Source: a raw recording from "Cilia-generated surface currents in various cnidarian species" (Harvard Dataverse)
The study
The authors filmed live cnidarians of many groups (corals, anemones, corallimorpharians, zoanthids, octocorals, hydrozoans, scyphozoans, cubozoans, a staurozoan) after applying fluorescent beads, to trace any water movement along the body surface and ask whether cilia drive it. There are usually three specimens or colonies per species, with no recorded treatments or controls.

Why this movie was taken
It is one recording of that survey: colony #1 of Tubastraea coccinea, a colonial stony coral with polyps in tubular skeletal cups. A concentrated suspension of 63-75 µm beads was applied at an unrecorded time. Magnified colour video under red fluorescence lighting, single view: beads are bright dots, clumps or clouds, or discs when out of focus. Cilia are not labelled and no tissue stain is recorded; tints depend on lighting. Orientation is unknown; the round black border is the edge of the optics. Excerpt from 19.0 to 48.9 s of a 56 s video, 300 frames about 0.1 s apart (one in 3 kept), shrunk 4.5x and cropped; about 14 µm per pixel (inferred). Beads can also move by sinking, leftover flow or animal movement, and can stick in mucus; whole-view shifts and focus or brightness changes may come from the camera or operator.

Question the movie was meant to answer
Do beads move relative to the coral surface, and if so where, in which direction and how fast?

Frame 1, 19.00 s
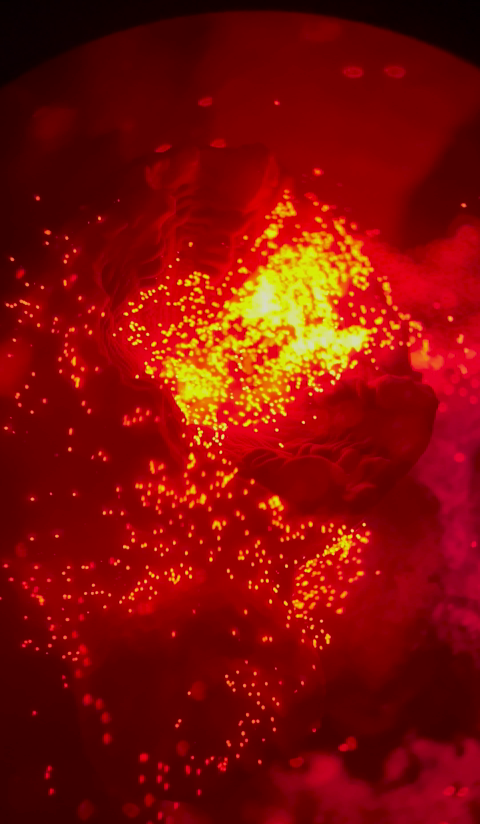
Tubastraea coccinea is a colonial stony coral without symbiotic algae, so its polyps live by catching food. Each polyp sits in a skeletal cup and has a mouth in an oral disc ringed by tentacles, and living tissue links it to its neighbours. In corals generally, the outer epithelium carries cilia and mucus-secreting cells. Their beating can carry a thin layer of water and mucus over the surface, bringing particles to the mouth or clearing sediment, while muscles extend or retract the polyp. The beads, about as large as small plankton, test whether this surface transports particles here, and which way.

At this moment the most heavily loaded polyp is probably at least partly contracted: its flanking tissue is thrown into folds and ridges, and I can see no clearly extended tentacles. It carries a dense heap of beads across what is probably its oral face, though I cannot make out a mouth. Beads are sparser on the surrounding tissue, with a smaller patch on a neighbouring rounded surface, perhaps another polyp. Blurred discs are beads at other depths, either suspended or on surfaces out of focus. The heap could reflect where the suspension landed, mucus trapping or ciliary gathering; one frame shows neither motion nor its cause.

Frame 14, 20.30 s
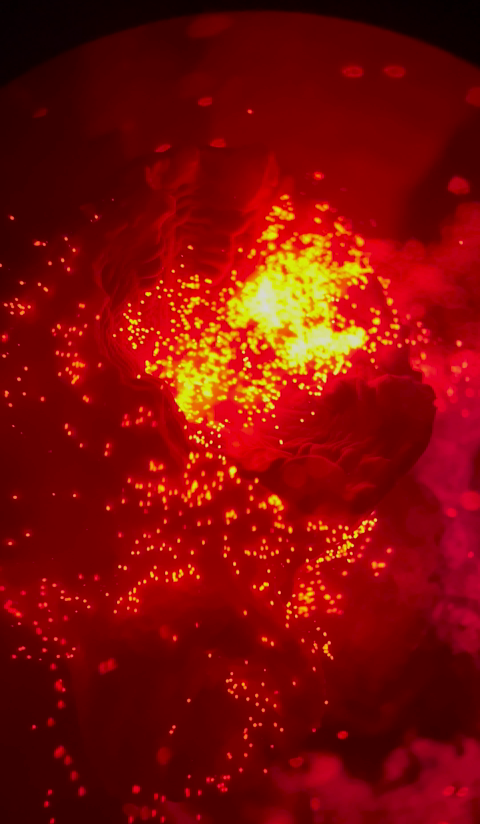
The loaded polyp is already moving beads across its oral face. In the strip between the dense side patch and the main heap, most beads that can be followed travel toward the heap, at a median of about 0.09 mm/s. Beads at the left rim and at the margin above the folded flank also shift inward, at about 0.04 mm/s, so the bead-covered area begins to shrink. The folds keep their shape and place, so muscle flexing is not tipping beads about. Inward movement from several sides suits ciliary sweeping in or just above mucus; beads sinking into a hollow could look similar. A blurred clump crosses the lower margin above the tissue and briefly hides some beads there.

A separate, faster movement carries blurred beads past the lower neighbour, away from the loaded polyp, at very roughly 0.8 mm/s, which fits bulk flow or sinking above the tissue. Beads on that neighbour's mound move far more slowly, mostly toward its centre at about 0.06 mm/s.

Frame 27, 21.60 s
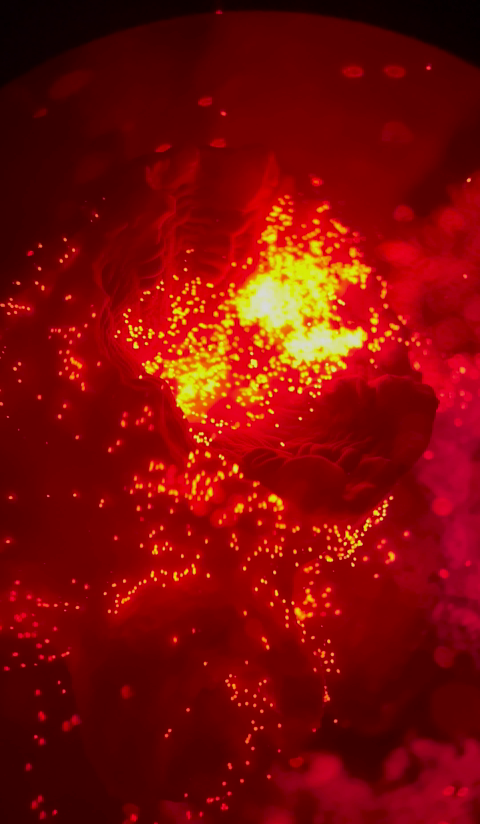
Two transports now run at different heights over the polyp. On the oral face, beads keep converging: in the strip between the side patch and the heap nearly all move toward the heap, at about 0.07 mm/s, while beads from the left rim and from the margin above the flank also come in. This inward drift, rather than wash-off alone, thins the lower edge and opens a gap beside the side patch. The dense core moves little. Above, blurred beads far apart, some well outside the colony outline, drift in broadly one direction, at about 0.6–0.9 mm/s over the colony and up to roughly 1.4 mm/s farther off. That spread fits bulk flow, perhaps with sinking, and it runs roughly against the beads crossing from side patch to heap.

A row of sharp beads beyond the folded flank shifts about 0.2 mm/s along it, also against the current. Nearby surface beads move less, so cilia or a local eddy could drive this row.

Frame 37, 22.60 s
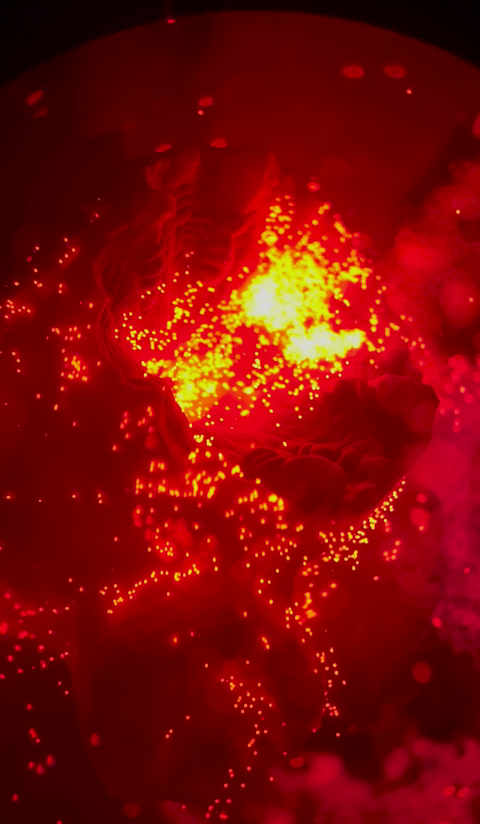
A narrow lane of surface transport now looks likelier beside the loaded polyp's folded flank. Beads stream along its edge against the overlying current, the foremost advancing about 0.35 mm/s while those behind move at roughly 0.1 mm/s, so the group draws out into a longer file. The flank's folds hold their shape and place, which rules against tissue stretching. Ciliary beating in or just above the mucus could move beads this way, but so could a return eddy in the lee of the polyp; the cilia themselves are not visible.

On the oral face the slower inward drift continues: beads between the side patch and the heap still head for the heap at about 0.07 mm/s, so it stays in place but gathers beads. In black corals, surface cilia carry particles toward the mouth at comparable or somewhat higher speeds [PMC13319206]. No mouth or swallowing is visible here.

Above the colony, the bulk current carries suspended beads the other way, mostly at 0.5–0.9 mm/s. Several blurred discs beyond the polyp do not move, so they probably rest on something out of focus.

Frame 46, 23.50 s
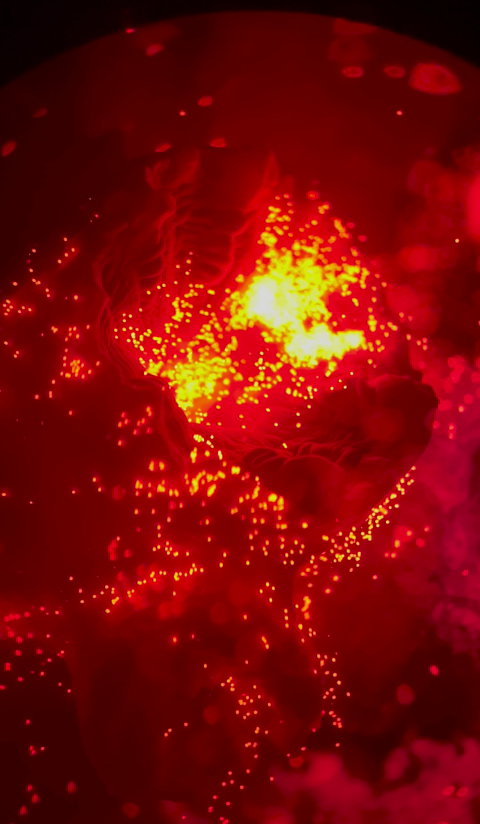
The narrow lane beside the folded flank persists: its leading beads advance another ~0.25 mm along the polyp's edge, about 0.27 mm/s, still against the water above. The file is now longer and straighter, while the flank's fold lines hold their place, so sustained shear close to the surface explains it better than a muscle twitch. Cilia could supply that shear. Beads at the opposite end, on the lower neighbour's margin, creep the other way at roughly 0.15–0.2 mm/s, however, so water diverging or eddying around the polyps remains a real alternative.

The overlying current carries suspended beads and blurred clumps past the colony mostly at 0.6–1.0 mm/s. Some rounded shapes over the folded flank shift or fade, so they were probably out-of-focus material above it rather than tissue bulges.

The polyp's heap keeps its position while beads continue to join it. In the strip facing the side patch, almost every bead followed moves toward the heap, at about 0.06 mm/s. This is convergence on a gathering site; whether a mouth lies under it cannot be seen.

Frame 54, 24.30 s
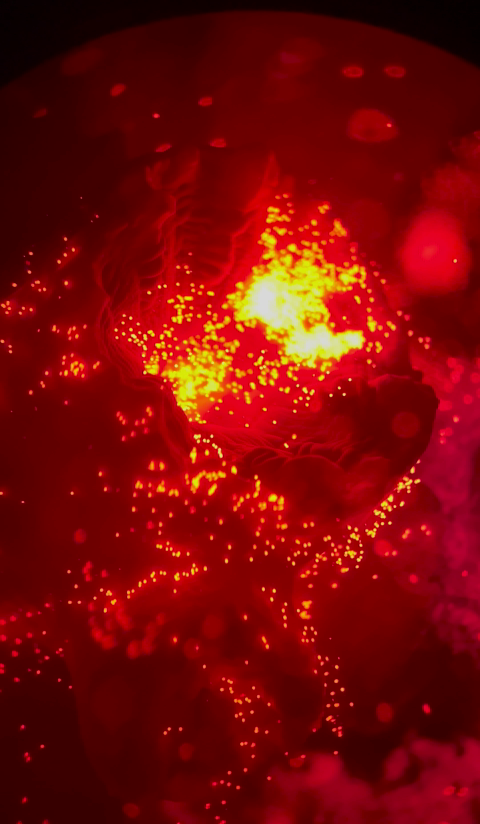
The water above the colony is strongly layered: the current is fast at some heights and slow at others. Two large, blurred bodies, probably beads or clumps well out of focus, sweep in from beyond the loaded polyp at about 1.4 mm/s, one of them toward its heap. Sharper suspended beads nearby go broadly the same way at only 0.3–0.4 mm/s and are overtaken. A shared direction with such different speeds fits bulk flow sheared over the colony, perhaps with sinking.

At the polyp's surface the folds hold, so muscle movement is not driving anything, yet sharp beads on the oral face still drift toward the heap at about 0.06 mm/s, across or against that current.

Beside the folded flank, the bead file loosens and its front gains only about 0.1 mm, slower than before. One or two beads come round the flank from the opposite side at about 0.2 mm/s, toward the file's front. Two near-surface streams meeting there would explain the slowing, whether cilia or an eddy drives them.

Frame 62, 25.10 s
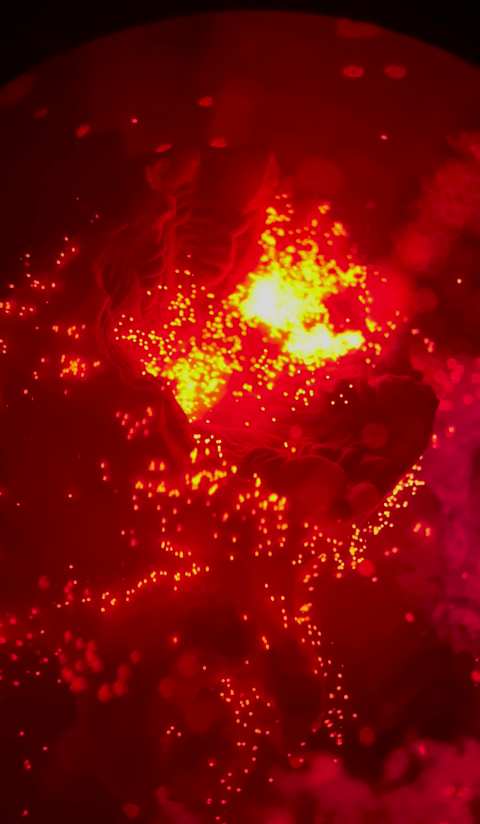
The current carries suspended material over the loaded polyp, while beads on its surface follow their own slow course. The brightest blurred body travels about 0.9 mm and now overlaps the heap's outer margin, at roughly 1.1 mm/s. Heap beads do not shift as it arrives, so it is probably passing overhead rather than settling. A fainter body runs parallel at about 1.3 mm/s, and more blurred clumps seem to line up behind the first, perhaps a plume of aggregated beads. Sharp suspended beads close by drift at only 0.2–0.4 mm/s, supporting flow that differs with height.

On the oral face, the strip beyond the side patch still empties toward the heap, most beads there moving at about 0.05 mm/s. A blurred disc slides across the folded flank at about 0.6 mm/s while the folds beneath keep their shape, so this again looks like overlying water.

The front of the bead file beside the flank makes almost no headway. That weakens a steady ciliary lane running right round the polyp; a meeting point of opposed near-surface flows, a fading eddy or mucus holding the beads would each fit.

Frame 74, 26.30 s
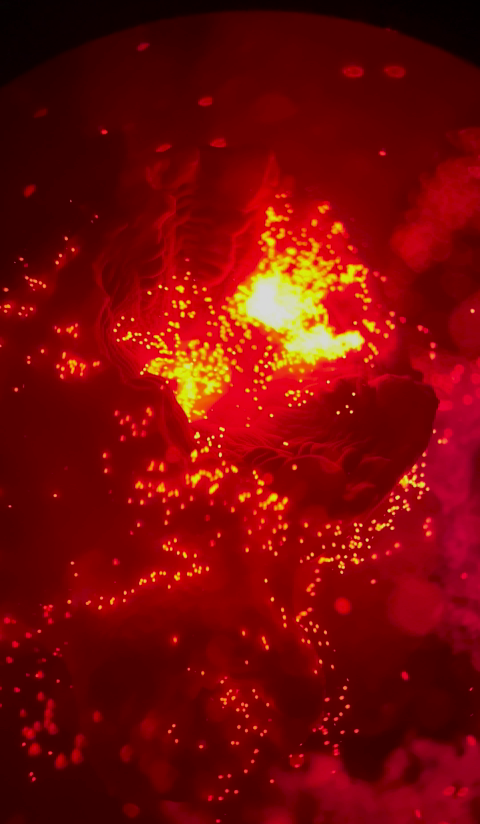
The loaded polyp's surface layer and the overlying current remain largely uncoupled. The large blurred body that overlapped the heap's margin crosses it without displacing the beads beneath, which supports its passing overhead. Rounded shapes over the folded flank also clear, leaving its main folds in place, so those too were suspended material. Beneath them, beads between the side patch and the heap go on creeping toward the heap at about 0.06 mm/s, and inside the side patch most moving beads head the same way. The bead-covered area has shrunk by about a third since the start while the core keeps its position, so the oral face is gathering beads rather than simply holding them.

Over the lower neighbour's edge, a cluster of blurred beads travels about 1.2 mm at a steady 1.0 mm/s. Its members keep nearly the same spacing, so they share one water layer or are loosely bound, perhaps by mucus. The sharp bead row beneath hardly shifts, except that its outermost beads creep outward at roughly 0.1–0.2 mm/s. Weak near-surface drag could explain this creep; cilia could add to it.

The file beside the flank still makes little net advance.

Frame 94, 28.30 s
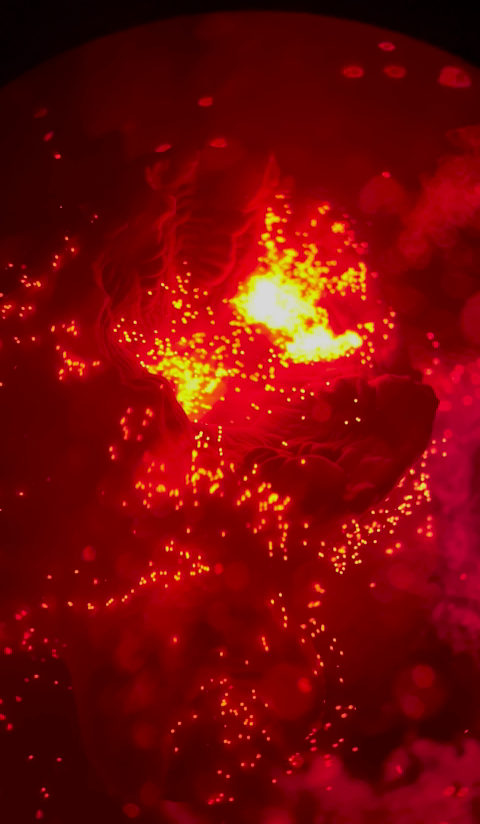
Water keeps shearing over the colony while the loaded polyp goes on concentrating beads beneath it. On the oral face, beads leave the edge of the side patch and travel toward the heap at about 0.05 mm/s, and the covered area keeps shrinking, with the folds still fixed. A few move the other way, so the transport is a strong bias rather than a uniform sheet.

A large out-of-focus body travels about 1.9 mm across to the lower neighbour at roughly 1.0 mm/s, passing a smaller, sharper bead that moves at about 0.7 mm/s on a steeper path. Another blurred body heads for the heap's margin at roughly 1.4 mm/s. Such different speeds and headings fit layered bulk flow, perhaps with some sinking.

The bead file beside the flank comes apart. Its far end barely creeps onward, but beads at its other end slip over the lower neighbour's margin at about 0.1 mm/s, so a gap opens between them. Inner beads on that neighbour stay fixed, so the tissue is not carrying the outer ones. Diverging near-surface flow around the two polyps explains this better than one continuous ciliary lane.

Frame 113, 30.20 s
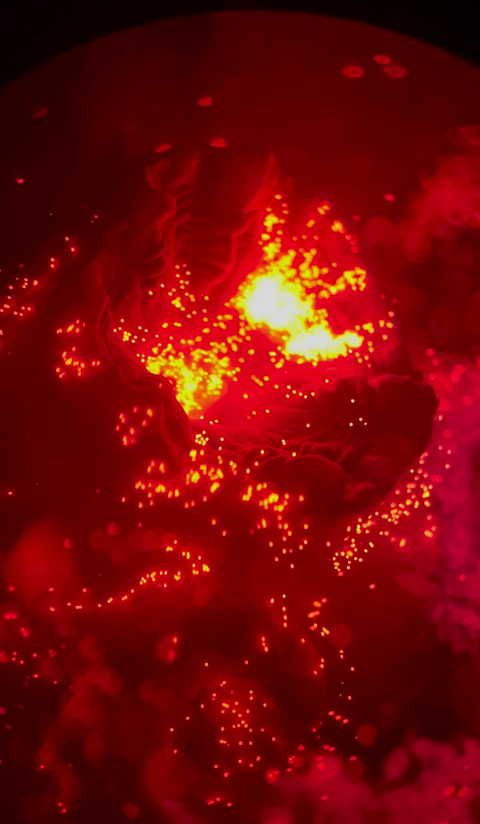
The loaded polyp's inward transport now shows on a second side. Beads scattered over the part of the oral face beyond the heap, which earlier showed no net direction, mostly drift back toward the heap at about 0.04 mm/s and draw into short strands. On the opposite side, beads from the side patch still approach at about 0.05 mm/s. Movement from opposed directions toward one site is hard to explain by a single current; cilia moving a mucus layer fits, although beads sliding into a hollow would look similar. The folds hold, and no mouth or swallowing is visible.

The overlying water still sweeps past. On the lower neighbour one blurred bead travels about 1.5 mm at roughly 0.8 mm/s and passes right beside a lone bead on the tissue, which does not move. Large blurred bodies cross at about 1.2 mm/s. The row on the lower neighbour stretches outward: its outermost beads creep at about 0.14 mm/s, those behind at about half that, and the inner end stays fixed. Their direction is close to the overlying flow, so drag is the simplest cause, although cilia could contribute.

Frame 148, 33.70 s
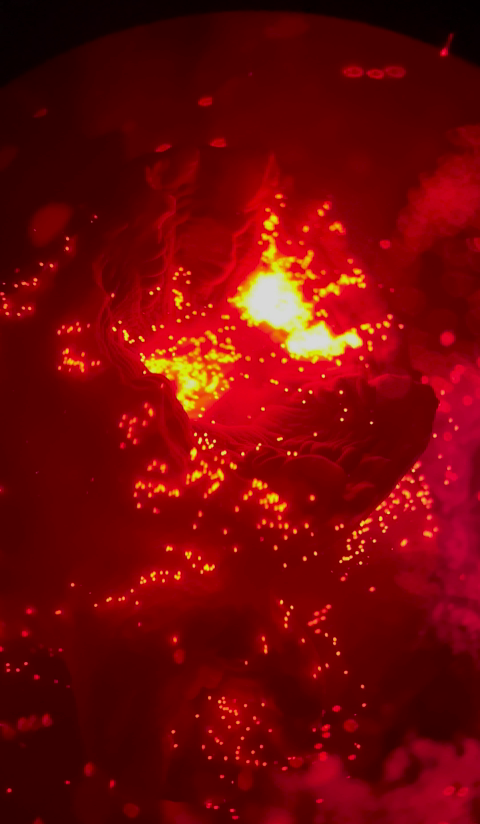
The loaded polyp's oral face keeps clearing toward its heap. Beads still leave the side patch for the heap at about 0.05 mm/s, and those on the heap's far side draw inward along strands at about 0.02 mm/s. The bead-covered area is now about half its starting value, with increasingly bare tissue between a compact two-lobed heap and the side patch. The folds have not moved, so this is transport over the tissue rather than contraction.

The overhead bead plume is clearing the lower neighbour, exposing its straight flank and showing that much of the earlier texture was suspended material. The current has not stopped: a string of four blurred beads crosses that flank at about 1.0 mm/s with its spacing kept, and several large blurred bodies enter from beyond the loaded polyp at 1.2–1.6 mm/s.

On the lower neighbour, movement stays patchy. Its row sheds outer beads at roughly 0.1–0.15 mm/s while inner beads hold, and one sharp bead moves about 0.5 mm onto the beaded mound at roughly 0.14 mm/s, passing beads that barely move. Weak drag, sinking down a slope or local ciliary transport could each do this, with adhesion holding the others.

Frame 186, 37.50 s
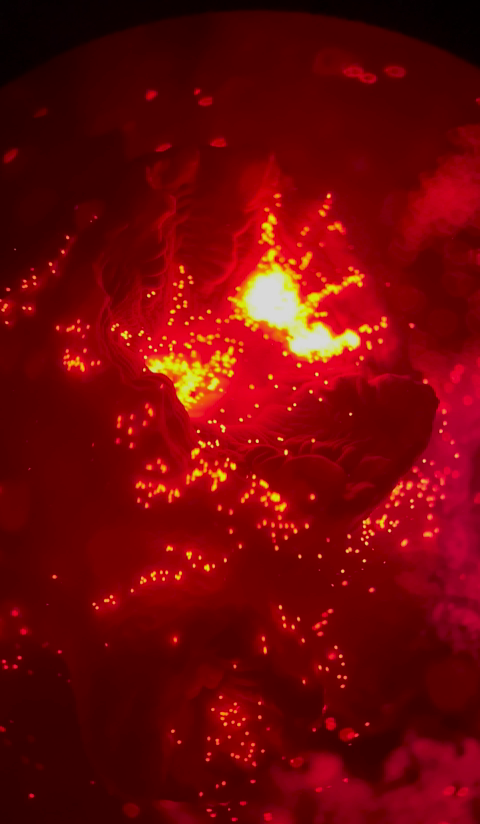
Water beside the lower neighbour now runs back toward the loaded polyp, roughly opposite to the overhead current. One blurred bead there is almost stationary at first, then from about 35.0 s moves upstream at roughly 0.3 mm/s, with neighbouring blurred beads starting the same way. It passes the sharp beads there without displacing them. Return flow reaching off-focus water strengthens the eddy explanation outside the oral face, though cilia could help drive it.

The lower neighbour's row still creeps outward, but unevenly: its end slows to about 0.06 mm/s while beads behind close in at 0.1 mm/s, and stragglers beyond continue at 0.15 mm/s. Local adhesion or mucus drag probably explains the bunching. The file beside the flank thins at its near end.

On the loaded polyp, inward transport slows but persists: beads cross from the side patch to the heap at about 0.04 mm/s, and beads beyond the heap draw in along strands. The heap's smaller lobe contracts slightly. A sharp bead overhead slows from about 1.0 to 0.6 mm/s as it nears the heap's outer strands, as expected on entering slower near-surface water. No swallowing is visible.

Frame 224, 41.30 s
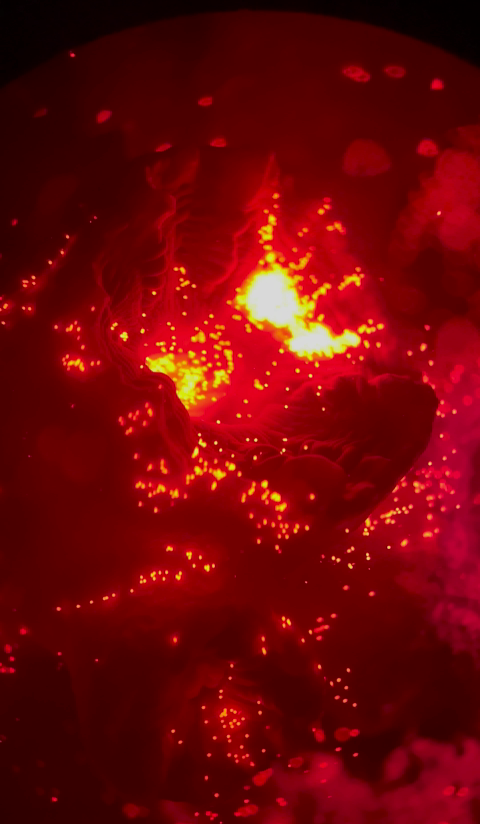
The loaded polyp's oral face is nearly sorted: beads still pass one by one from the side patch to the heap, but the typical inward drift has fallen to about 0.02 mm/s because most loose beads have already joined a clump. On the heap's far side, the remaining beads creep in along the strands at a similar pace. A stream that fades as its supply runs down fits continuing surface transport, though adhesion in mucus could also be slowing it.

The lower neighbour shows slower patterns under the faster current. Its bead row unspools into a thin file: the inner beads hold, while the outermost advances about 0.55 mm, at about 0.15 mm/s. Drag from overlying water explains this, with inner beads probably stuck in mucus, although cilia could contribute. On the beaded mound, two beads climb some 0.4 mm toward the central cluster while others shift away from it, and the cluster as a whole does not tighten.

Above the colony, bodies still enter at about 0.7–1.4 mm/s. The sharp bead crossing the loaded polyp's outer strands slows only slightly, to roughly 0.5 mm/s, before it is lost among the heap's beads, so capture is unproven.

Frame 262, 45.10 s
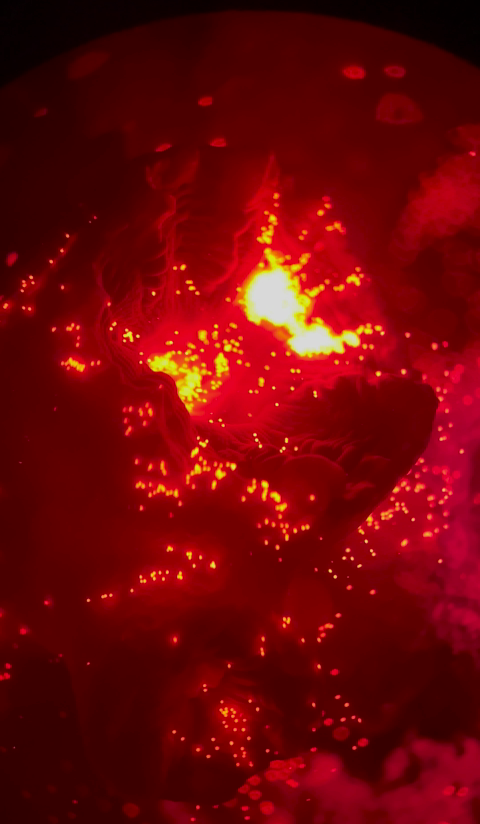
The loaded polyp's gathered beads sit beneath moving water, and the last loose ones still trickle in. A few cross from the side patch to the heap, about 0.02 mm/s being typical, but a couple now go the other way, and the strands beyond the heap have almost stopped. The folds hold.

Overhead, a sharp bead travels about 2.0 mm toward the outer end of the heap's smaller lobe, slowing gradually from about 0.6 to just under 0.5 mm/s, as expected where friction retards water near a surface. Two blurred beads cover similar ground at a steadier 0.8–0.9 mm/s and reach the heap's outer strands without visibly slowing or stopping, so they are probably still above it. They look smaller as they go, suggesting a change in height, perhaps sinking.

On the lower neighbour, the row keeps shedding its tip: inner beads stay fixed, the gap widens, and the outermost bead appears to leave at about 0.2 mm/s. Drag on freed beads would explain that; cilia could contribute. On the mound, beads mostly keep their places and no convergence is seen.

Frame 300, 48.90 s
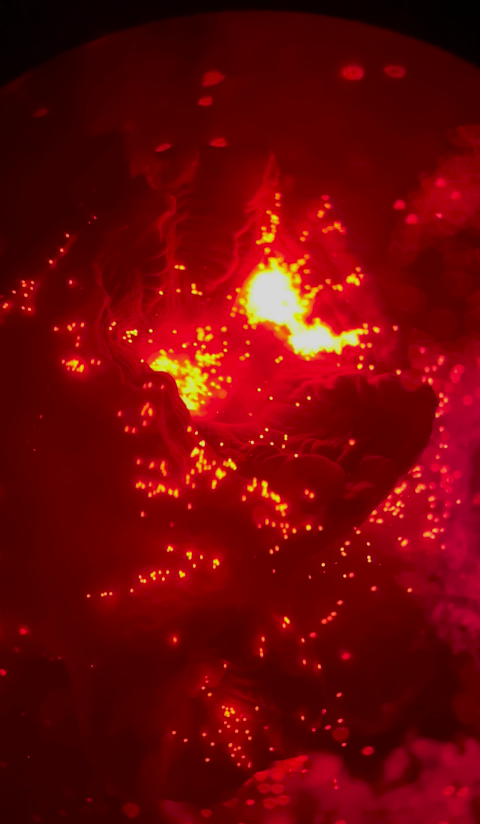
Close to the lower neighbour's tissue, bead movement now splits in two directions beneath the faster current. In a short string of beads upslope of the mound, one bead peels off at about 0.1 mm/s and slips between two stationary beads. From about 47.6 s a second follows it, while the string's opposite end creeps the other way at about 0.05 mm/s, so the string lengthens. Tissue stretching should have shifted the stationary beads too, so diverging near-surface flow, with some beads stuck in mucus, fits better. A nearby blurred bead, almost still at first, speeds up to nearly 0.2 mm/s against the overhead current, which carries large bodies at 0.7–1.1 mm/s.

On the loaded polyp the clumps hold, and the traffic between side patch and heap is sparse, with beads going both ways though more still head for the heap. The sharp bead that approached the smaller lobe apparently passes its outer end and crosses the folded flank at a steady 0.4 mm/s, so the polyp did not capture it. Surface transport toward the heap is therefore real but nearly finished; no mouth or swallowing is visible, and nothing here shows cilia directly.

